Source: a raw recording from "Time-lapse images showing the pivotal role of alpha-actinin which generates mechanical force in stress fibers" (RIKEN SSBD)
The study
The authors compare mouse C2C12 myoblasts expressing an shRNA against all four isoforms of the actin crosslinker alpha-actinin with cells expressing a non-targeting shRNA. The collection holds confocal time-lapse of stress fibers, FRAP of GFP-actin on a stress fiber, and phase-contrast migration movies on glass or 2.3 kPa polyacrylamide gel.

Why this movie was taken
It is one of several control recordings in the single-cell migration assay. Live cells expressing the non-targeting shRNA were seeded sparsely on fibronectin-coated glass and grown overnight. It is a single panel; grey is phase contrast (Nikon BioStation IM, 37 C, 5% CO2), with no fluorescence. There are 25 frames, 10 min apart, from 0 to 240 min; 0.441 µm per pixel, field 353 x 265 µm. No stimulus or drug is recorded. Seven focal planes 2 µm apart were taken; only the sharpest overall is shown throughout. Contrast is fixed, so bright halos can clip; drift and background are uncorrected. Whole-field brightness changes are probably instrumental, and stationary blurred rings or shading probably out-of-focus material or optics (both inferred). This recording was not chosen for its content and may be uneventful.

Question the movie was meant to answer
How do control cells on glass behave over four hours, in shape and position, as a reference for alpha-actinin knockdown cells?

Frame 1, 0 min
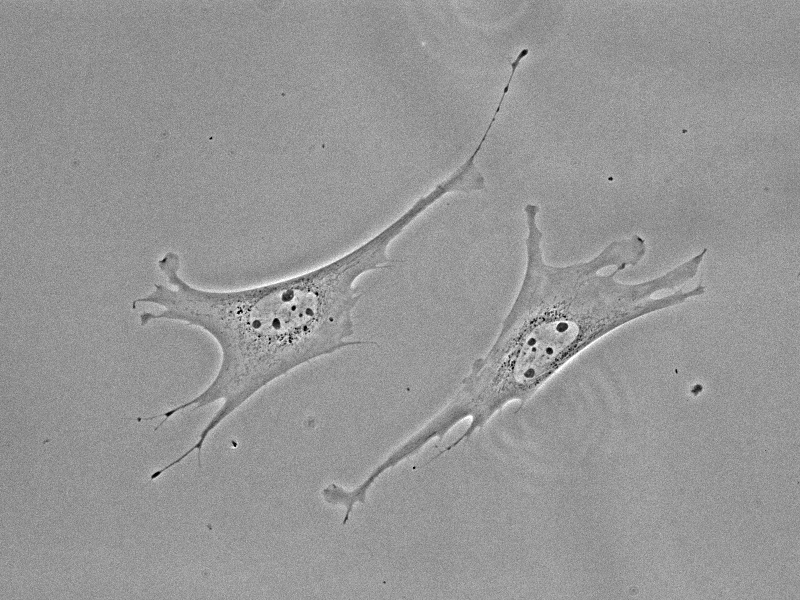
Two mouse C2C12 myoblasts, unfused and not touching, are holding themselves stretched on fibronectin by pulling against their adhesions. In such cells, integrins grip fibronectin, actin polymerization pushes out lamellipodia, and myosin II tensions stress fibers anchored at focal adhesions. Alpha-actinin crosslinks those actin filaments and also sits at the adhesions. Migration requires protrusion at one end and release at the other. Here the non-targeting shRNA should leave alpha-actinin in place, so the movie sets the baseline for how control cells change shape and move on rigid glass.

Both cells are well spread and multipolar, roughly 200–250 µm from tip to tip. Their smooth, inward-curving edges between pointed corners fit contractile cortex or peripheral actin bundles strung between adhesions, though phase contrast shows neither directly. The left cell ends in a thin, beaded strand about 50 µm long with a dense tip, probably a tail still stuck after the body withdrew; a thin exploratory process is possible. The right cell carries small, broad-ended protrusions at both ends, so neither cell has an obvious single front. Each has one flat oval nucleus with dark nucleoli, ringed by granules that are probably vesicles, lysosomes or lipid droplets, and neither is rounded for mitosis. Direction of travel cannot be judged yet.

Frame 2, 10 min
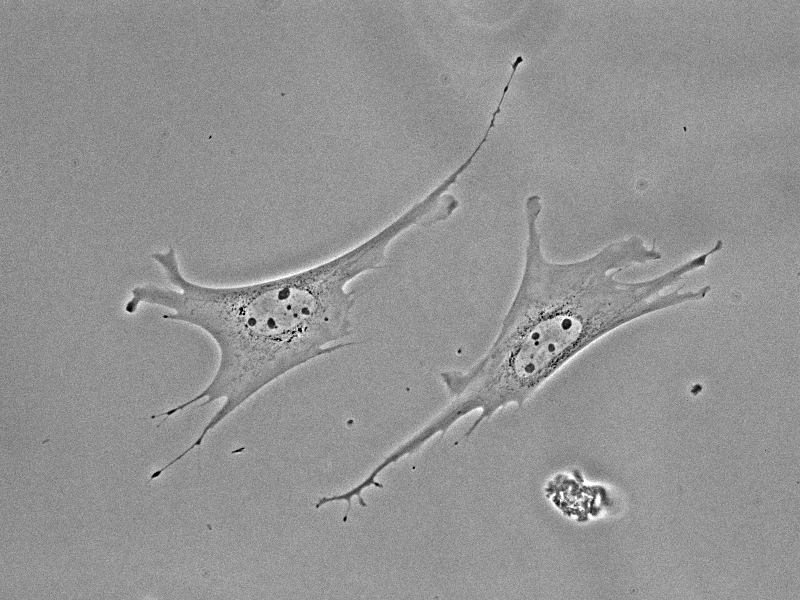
Both myoblasts are remodelling their edges faster than they move their bodies: each nucleus shifts only about 2 µm. In the left cell, the broad lamella beside the base of the long strand folds back toward the body by roughly 13 µm, and the strand's dense tip slides inward by about 4 µm. This favours a retracting tail over an exploratory process, probably with myosin II tension pulling against weakening adhesions. Of the cell's two thin, beaded processes on the flank away from the strand, one keeps its tip in place while the other's end bead slides in by about 6 µm, so those contacts do not all hold. Its cluster of short processes at the end opposite the strand also reorganizes: one forks and the next condenses to a dense tip, which fits competing protrusion and contraction.

The right cell is becoming more asymmetric. Its broad end lengthens by several micrometres at several points, while the flattened fan at its narrow end collapses into a thin stalk with short, dark-tipped branches, like retraction fibers. A new lamellipodium-like tab also grows from its flank, so protrusion is not confined to one front. Persistent polarity remains unproven.

The rough clump that appeared nearby is probably settled debris or a dead cell, not a migrating myoblast.

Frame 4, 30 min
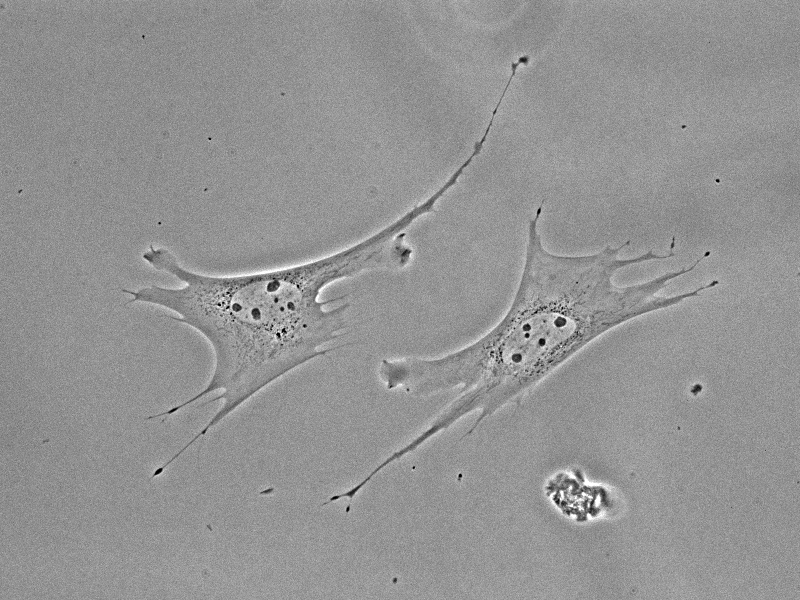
The right myoblast is shifting its protrusive activity to a new side. Its flank tab has become a broad lamella, its tip advancing about 27 µm at a nearly constant 1.3–1.4 µm/min, probably by Arp2/3-driven actin assembly on fresh integrin contacts. Over the same interval, the fans at its former broad end shrink to thin, dark-tipped spikes, so the growth seen there at 10 min did not persist. The nucleus follows by only about 5 µm and turns clockwise by roughly 10°, while the narrow tail stays anchored. The lamella heads toward the left cell, but they do not touch, and guidance by the neighbour is only a guess.

The left myoblast's nucleus moves about 7 µm away from the flank facing its neighbour. That edge recedes roughly 12 µm at its deepest cleft, leaving fingers like retraction fibers, while the opposite short processes alternately spread and thin. The long strand's tip holds, so its earlier inward slide has stalled. The ruffled lobe near the strand's base now lies about 30 µm closer to the cell body, after an intermediate position at 20 min, so the same ruffle probably travelled inward at 1–2 µm/min and condensed into a raised fold.

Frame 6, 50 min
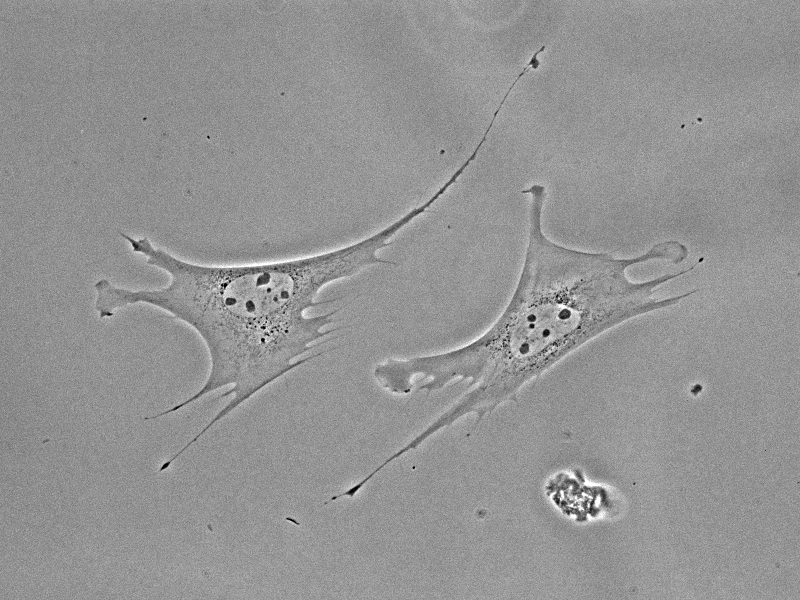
The left myoblast is developing a net direction, away from its neighbour. Its two short processes on that side each advance about 12 µm, taking turns: the upper spreads a fan that then collapses to a spiky tip, while the lower widens into one. This fits actin-driven spreading competing with myosin II retraction. The nucleus follows by about 4.5 µm, and the facing flank clefts more deeply, leaving fibers where contacts still hold. The ruffled lobe there withdraws.

The long strand's dense tip moves outward by roughly 5 µm and sprouts a fine point, so it is not just a passive retracting tail, as I favoured earlier; its tip can still protrude.

The right myoblast's flank lamella stalls: its edge turns ragged, then re-spreads into a rounded fan, with only about 3 µm net gain. Meanwhile its upper corner lengthens and a spike at the former broad end spreads into a paddle. The nucleus shifts about 5 µm toward those corners, so the switch of front at 30 min was not lasting.

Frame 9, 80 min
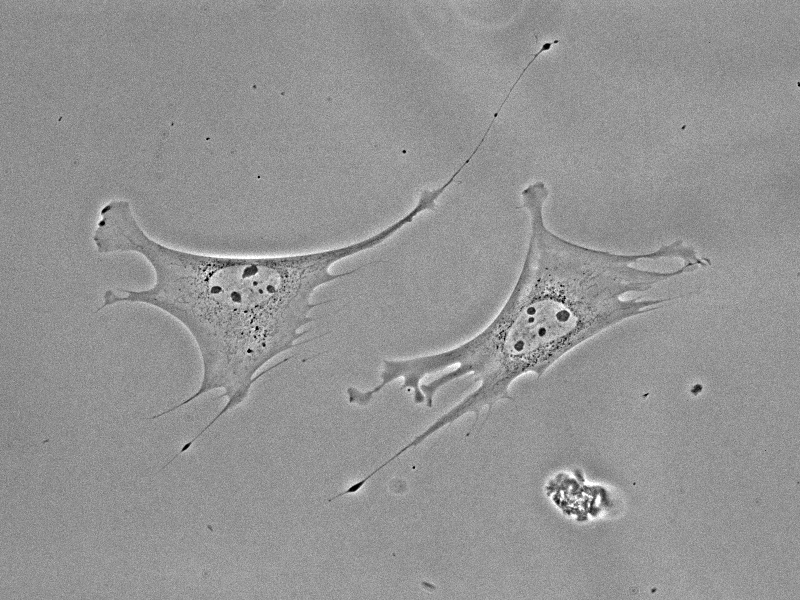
The left myoblast is now releasing its trailing side while it keeps moving away from its neighbour. Its nucleus advances another 7 µm or so, and the upper front process spreads from a spiky tip into a fan roughly 20 µm wide as the lower one shrinks to a point, reversing their roles. The dense swelling on the rear lower process slides inward about 12 µm, speeding up from roughly 0.3 to 0.6 µm/min and leaving a fine fiber behind. Adhesions there are probably yielding to myosin II tension.

The long strand's dense tip steps outward about 8–10 µm early, then holds, while cytoplasm drains from the shaft to leave a thin beaded thread. A small ruffle forms where the thread meets the thicker base.

The right myoblast protrudes without travelling; its nucleus barely moves. Its flank lamella extends about 12 µm in 10 min but splits into branches, with a tip that condenses and re-spreads. Its upper corner retracts and regrows, and its paddle reaches a neighbouring spike, enclosing a gap. Competing anchored fronts probably balance each other.

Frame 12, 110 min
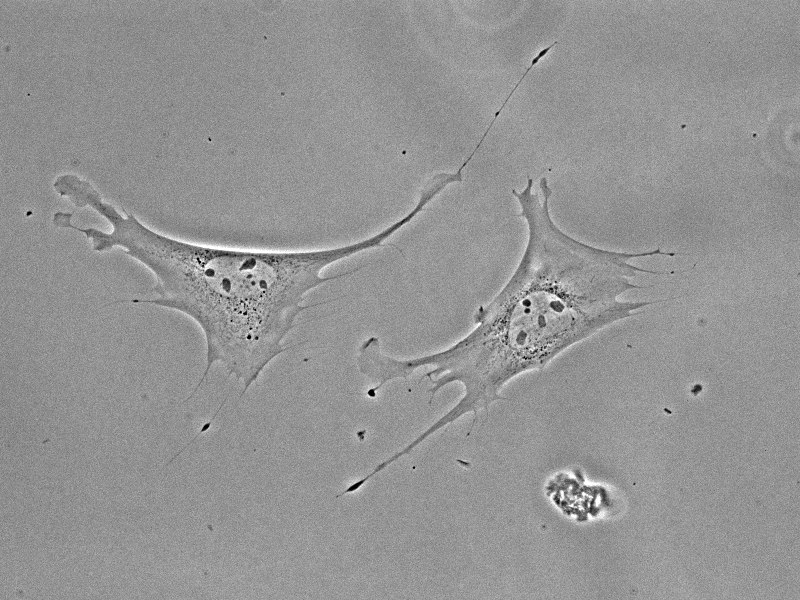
The left myoblast is committing to one of its two front processes, breaking the alternation seen earlier. Its upper fan cleaves into two arms, the deepest splitting coming between 90 and 100 min, and the leading edge gains roughly 18 µm in all. Meanwhile the lower process withdraws about 12 µm to a dense bead on a fine fiber. The winning front probably keeps making integrin contacts while the other loses grip. The nucleus follows by about 5 µm, toward the upper front.

Its rear swelling slides in another 12 µm, slowing from about 0.5 to 0.3 µm/min as cytoplasm drains from the thinning neck, so the last fiber still holds. Yet the long tail's base spreads a lamella about 15 µm outward by 110 min, and the thread beyond straightens, suggesting tension. The tail can therefore still protrude.

The right myoblast keeps probing without committing. Its upper corner condenses to a dense tip at 90 min, throws out a round fan about 13 µm across by 100 min, then splits into two points, while its flank lamella collapses and re-spreads as a fan within 10 min; the enclosed gap opens as the paddle thins to spikes. Its nucleus moves only about 4 µm, while its narrow tail stays anchored.

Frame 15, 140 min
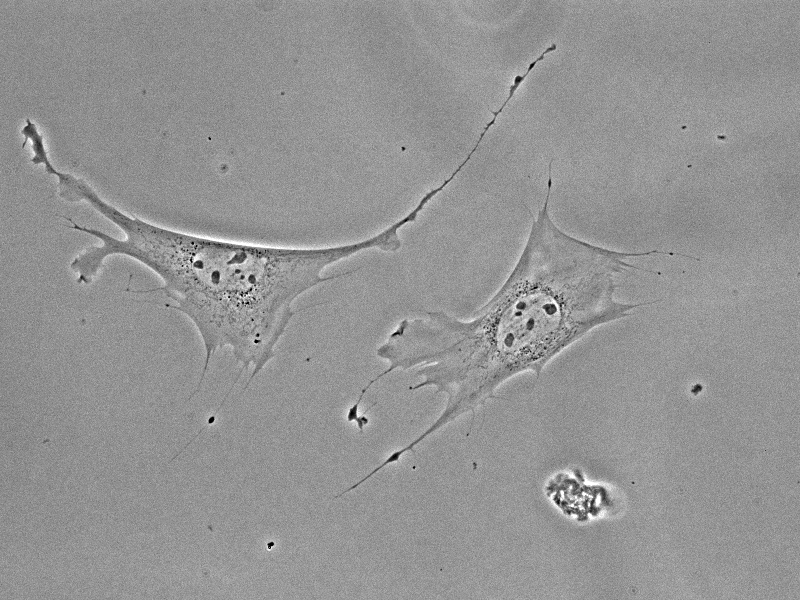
The left myoblast keeps its commitment to the upper front, but its leading sheet becomes a narrow arm. The arm's tip advances about 29 µm, mostly after 120 min at 1.3–1.5 µm/min, then condenses beyond a thin neck, so grip there may be weak. The sister arm thins to a spike, yet sprouts a new fan from its side by 140 min. The losing lower process withdraws another 14 µm, and the nucleus follows the front by about 6 µm. The rear swelling creeps in only about 4 µm. Along the tail, the lamella moves outward as a packet and disperses into beads while the tip holds, probably cytoplasm redistributing along an anchored thread.

The right myoblast reorganizes its flank: a second lobe erupts, then by 140 min a broad sheet forms as the outer arm collapses to a fine fiber ending in a dense clump. The clump very probably includes captured debris: a dark particle lay still on the glass beside the arm from 110 to 130 min, and by 140 min its spot is empty and a similar particle sits on the clump. The upper corner shrinks to a beaded spike. Its tail swelling, almost stationary before, slides in roughly 20 µm after 130 min, though the end fiber holds. With the nucleus shifting 4 µm toward the sheet, polarity may be emerging.

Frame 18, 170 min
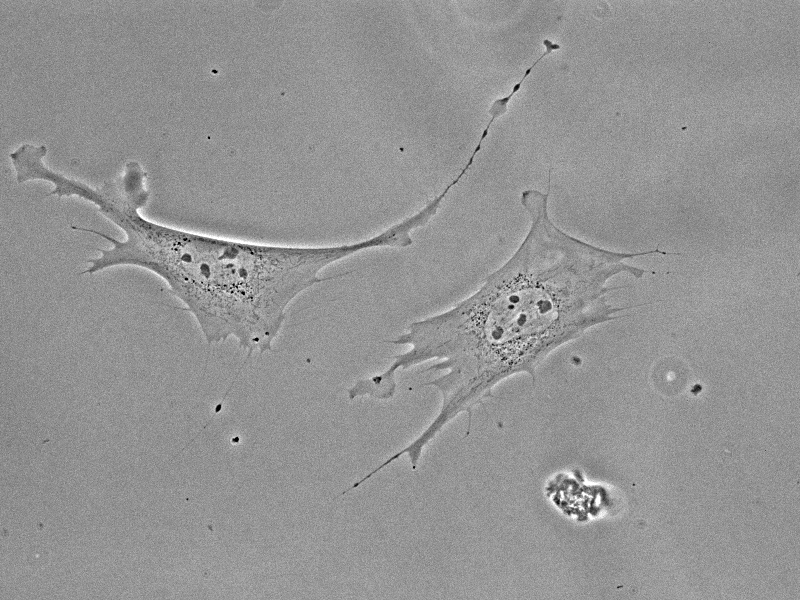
The left myoblast keeps travelling away from its neighbour, its nucleus advancing about 5 µm, as its front loses and rebuilds its tip. The arm's neck fills out by 150 min while its old tip pulls back about 11 µm into a dense knob; by 170 min the knob is replaced by a fan that reaches about as far from the body as the 140 min tip did, but on a new line. The weakly gripped end therefore let go, and the arm behind it re-spread. The sister process cycles through bead, fan and spikes. After 160 min, a thick lobe about 20 µm long erupts beside the arm's base, probably a ruffle not yet firmly attached. Trailing spikes shorten.

Along the tail, a lamella-like packet appears to travel outward at about 1.4, then 3 µm/min. Neuronal actin waves travel at a similar 2–3 µm/min and flare the membrane as they pass [PMC5741660], so local actin assembly now seems as plausible as my earlier passive cytoplasmic redistribution.

The right myoblast's nucleus moves about 4 µm toward its flank sheet, weakly supporting polarity. The dense clump is drawn in about 20 µm as a fan spreads around it, but the sheet turns spiky, a new paddle forms at the upper corner, and the tail still holds.

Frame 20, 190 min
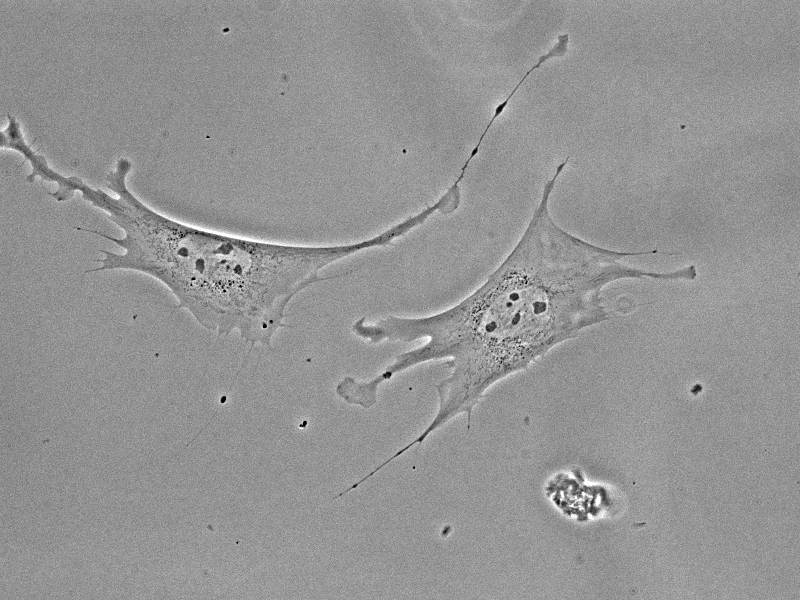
The left myoblast keeps feeding its chosen front. Its leading fan broadens to reach the field edge by 180 min, then narrows by 190 min to an arm with side tabs, its true tip partly out of view. The thick lobe at the arm's base becomes a tapered, flat process within 10 min and now anchors the concave edge, so it probably gained adhesions. The nucleus advances only about 3 µm and the rear swelling about 4 µm.

The long strand's end fan at 190 min reaches about 5 µm further, after a triangular swelling appeared just behind the tip at 180 min. A wave arriving at about 3 µm/min would fit, but a bead remains at the packet's old site, so its identity is uncertain.

The right myoblast protrudes oppositely: a far-side process grows steadily by about 24 µm, a flank arm about 18 µm mostly after 180 min, while the upper corner sharpens outward. With its tail tip anchored, the nucleus moves only about 2 µm, so travel toward the flank has slowed and opposed traction is probable. Yet the nucleus also turns clockwise by about 10°, away from the line of the tail and toward the line joining the two growing arms, so the cell's main tension axis may be changing without net travel.

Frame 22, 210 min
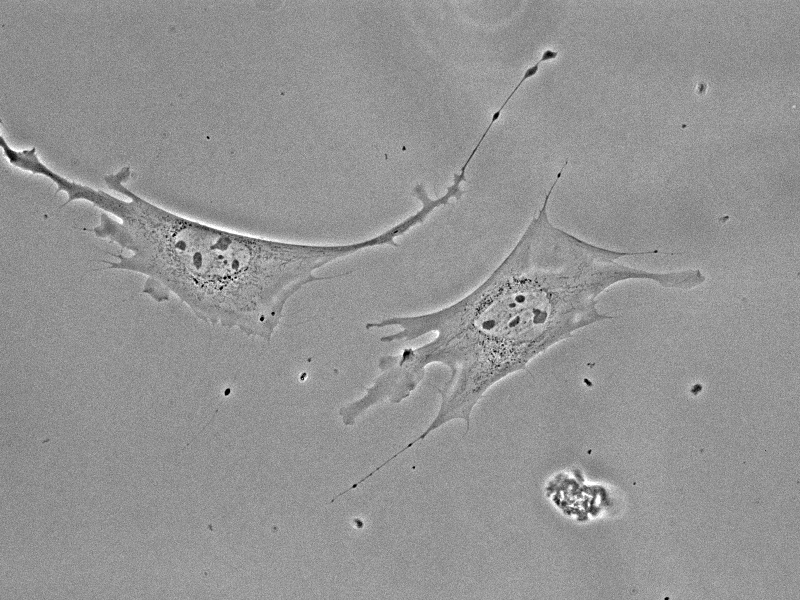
The left myoblast is rebuilding its front by cycles of spreading and contraction, with little net travel. By 200 min its arm opens into a sheet about 24 µm wide, its tip back in view; by 210 min that sheet contracts into a dense, narrow arm that again leaves the field. Two thin lobes erupt along the front flank in the last 10 min. The nucleus moves about 2.5 µm and the rear swelling about 4 µm.

The long strand's end fan collapses within 10 min, withdrawing roughly 10 µm to a dense bead, so its earlier gain did not become firm adhesion.

The right myoblast's flank arm broadens into a ragged sheet while the dense clump on it moves inward about 13 µm, near 0.6 µm/min. If the clump is captured debris bound on top, actin retrograde flow probably carries it. Opposite, the far-side process slows, gaining about 4 µm; the upper corner drains to a thread with its tip held. The nucleus barely moves, consistent with opposed traction, but it turns clockwise by about 15°, so its long axis comes to lie near the line between flank sheet and far-side process. Forces from those arms, passed through the cytoskeleton, probably realign it.

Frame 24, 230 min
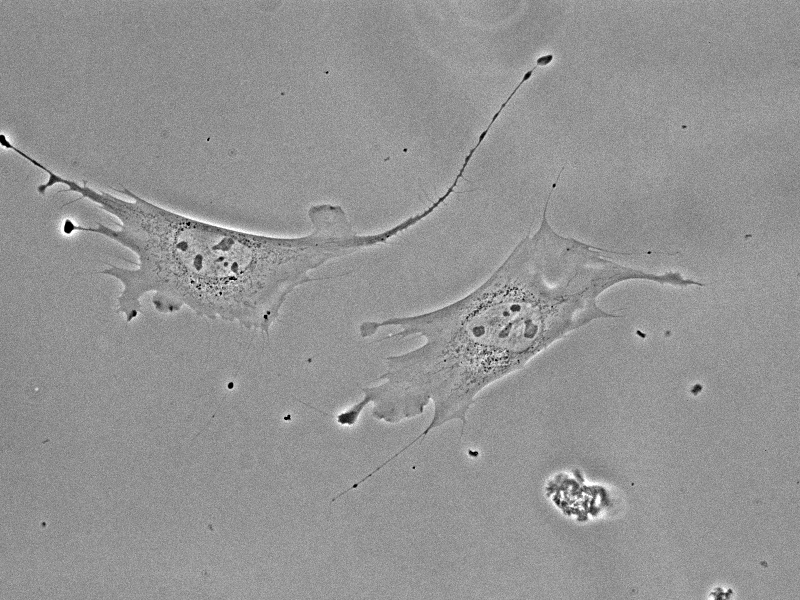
The right myoblast is now shifting its body toward the flank facing its neighbour. Its nucleus moves about 5 µm that way, mostly after 220 min, the largest step in some time. A fan fills the cleft between flank sheet and tail while the outer arm condenses into a thick, dense tip trailing a fine fiber. The far-side process collapses to spikes without losing its end, and the tail tip holds, so traction there has probably weakened rather than released. The inner clump is no longer distinct by 220 min; it may have come loose, broken up or been taken into the granular cytoplasm, so whether retrograde flow carried it remains unsettled.

The left myoblast's front loses spread area and its nucleus stalls. The main arm drains to a beaded thread; the arm beneath advances about 17 µm by 220 min, then rounds into a haloed bead, suggesting poor adhesion. On the tail, the lamellar packet moves outward and disperses into beads as a new lamella, about 15 µm across, erupts at the base, supporting recurrent local actin assembly.

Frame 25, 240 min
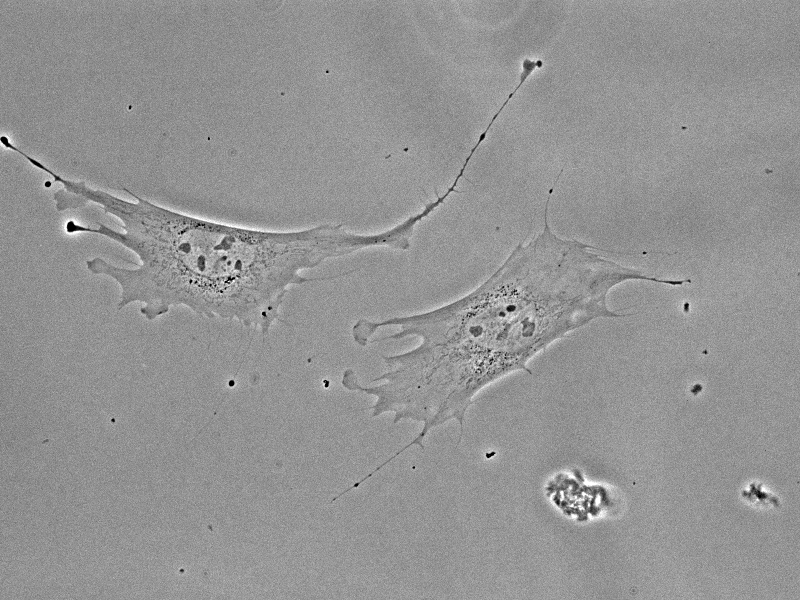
The right myoblast is trading tip attachments while its body barely advances: its nucleus moves only 1–2 µm toward the flank, so the 230 min step has not yet become sustained travel. The thick flank arm and its fiber disappear, and a thin paddle spreads about 17 µm away, probably the same arm released and re-spread. The adjoining fan shrinks to spikes. The opposite process thins and withdraws about 5 µm, yet the tail tip holds. The nucleus has nonetheless turned clockwise by about 55° since 0 min, from the line of the tail toward the line between flank and opposite process, so the cell has reorganized its axis more than it has travelled.

The left myoblast has paused, its nucleus about 1 µm back from the front. The main arm's tip holds while cytoplasm refills its thread, the beaded arm stays poorly spread, and the lower process rounds into a lobe. The long strand's dense end slides in about 5 µm, so that attachment is yielding slowly. The lamella at the tail's base flattens as another appears about 33 µm further out, on the opposite side; a wave at 3 µm/min or independent assembly would fit.

Over four hours, these controls remodelled edges constantly, but anchored, competing processes limited travel.

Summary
Mouse myoblasts move by pushing out edges with actin, gripping fibronectin through integrins, and contracting against that grip with myosin II. Here both cells stayed spread, multipolar and unfused; neither divided nor touched the other.

The left myoblast moved away from its neighbour. Two front processes alternated until about 80 min; from 110 min the upper one won and advanced fastest at 120–140 min, though its tip pulled back by 150 min and re-spread. Its rear swelling slid inward. Its nucleus covered most of its path by 190 min, then stalled as the front narrowed. Its long tail stayed attached and still formed lamellae, but its end slid inward after 190 min.

The right myoblast moved its front repeatedly: a flank lamella advanced at 1.3–1.4 µm/min by 30 min and stalled by 50 min. Opposed processes grew at 190 min, and the nucleus stepped toward the flank near 230 min without continuing. Its nucleus also turned clockwise by about 55°, much of it at 170–210 min, toward the line of those opposed processes. Its tail end held throughout. Opposed traction probably limited travel, though no force was measured.

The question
Partly answered. These controls remodelled their edges within 10 min but moved their bodies slowly. Comparing 0 and 240 min, the left nucleus moved about 40 µm (10 µm/h) on a fairly straight path, and the right about 21 µm (5 µm/h) on a bent one. Summed along their 10-min steps, the two covered similar paths, about 47 and 44 µm, so they differed in persistence more than in speed. Fixed debris stayed in place, so drift hardly contributes. The 0, 50, 140 and 190 min frames show the left cell's travel; 190 and 240 min show its pause and the right cell's competing processes. Two cells cannot define a control population: in other control recordings one cell divides and others round up and break down. Without knockdown cells analysed alongside or an actin label, the movie cannot show what alpha-actinin contributes.

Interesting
1. Lamella-like packets recur along the left myoblast's anchored tail (110–140, 150–170, 190–240 min), some apparently moving outward at 1.4–3 µm/min; an earlier ruffle (0–30 min) moved inward instead. Neuronal actin waves travel at 2–3 µm/min [PMC5741660], but these packets could also be cytoplasm redistributing. Confidence is moderate for recurrence, low for waves. Imaging LifeAct with a cytosolic volume marker every 10 s, with and without Arp2/3 inhibition, would separate these.

2. The left cell's rear swelling becomes a compact bead sliding about 50 µm inward, fastest (about 0.6 µm/min) near 80 min. A fine fiber remains beyond it, fading late, and from 140 min the bead keeps roughly 30 µm behind the trailing edge, as if towed. Motion is clear; the cause is not. Membrane tension or residual actomyosin could pull it. Membrane and actin labels, blebbistatin and laser cutting of the fiber would test this; a tetraspanin marker would check for a migrasome-like body, since migrasomes form by local swelling of retraction fibers [PMC9950420].

3. Both nuclei turn clockwise, the right by about 55° and the left by about 30°, without matching travel in the right cell. Confidence in the turning is high; that changing tension axes drive it is a guess. Nucleoli also look rounder at 0 min than at 240 min and nuclear outlines fade, which could be flattening or focus. Confocal stacks with nuclear-envelope and nucleolar markers, traction force imaging, and myosin II or dynein inhibition would test these.

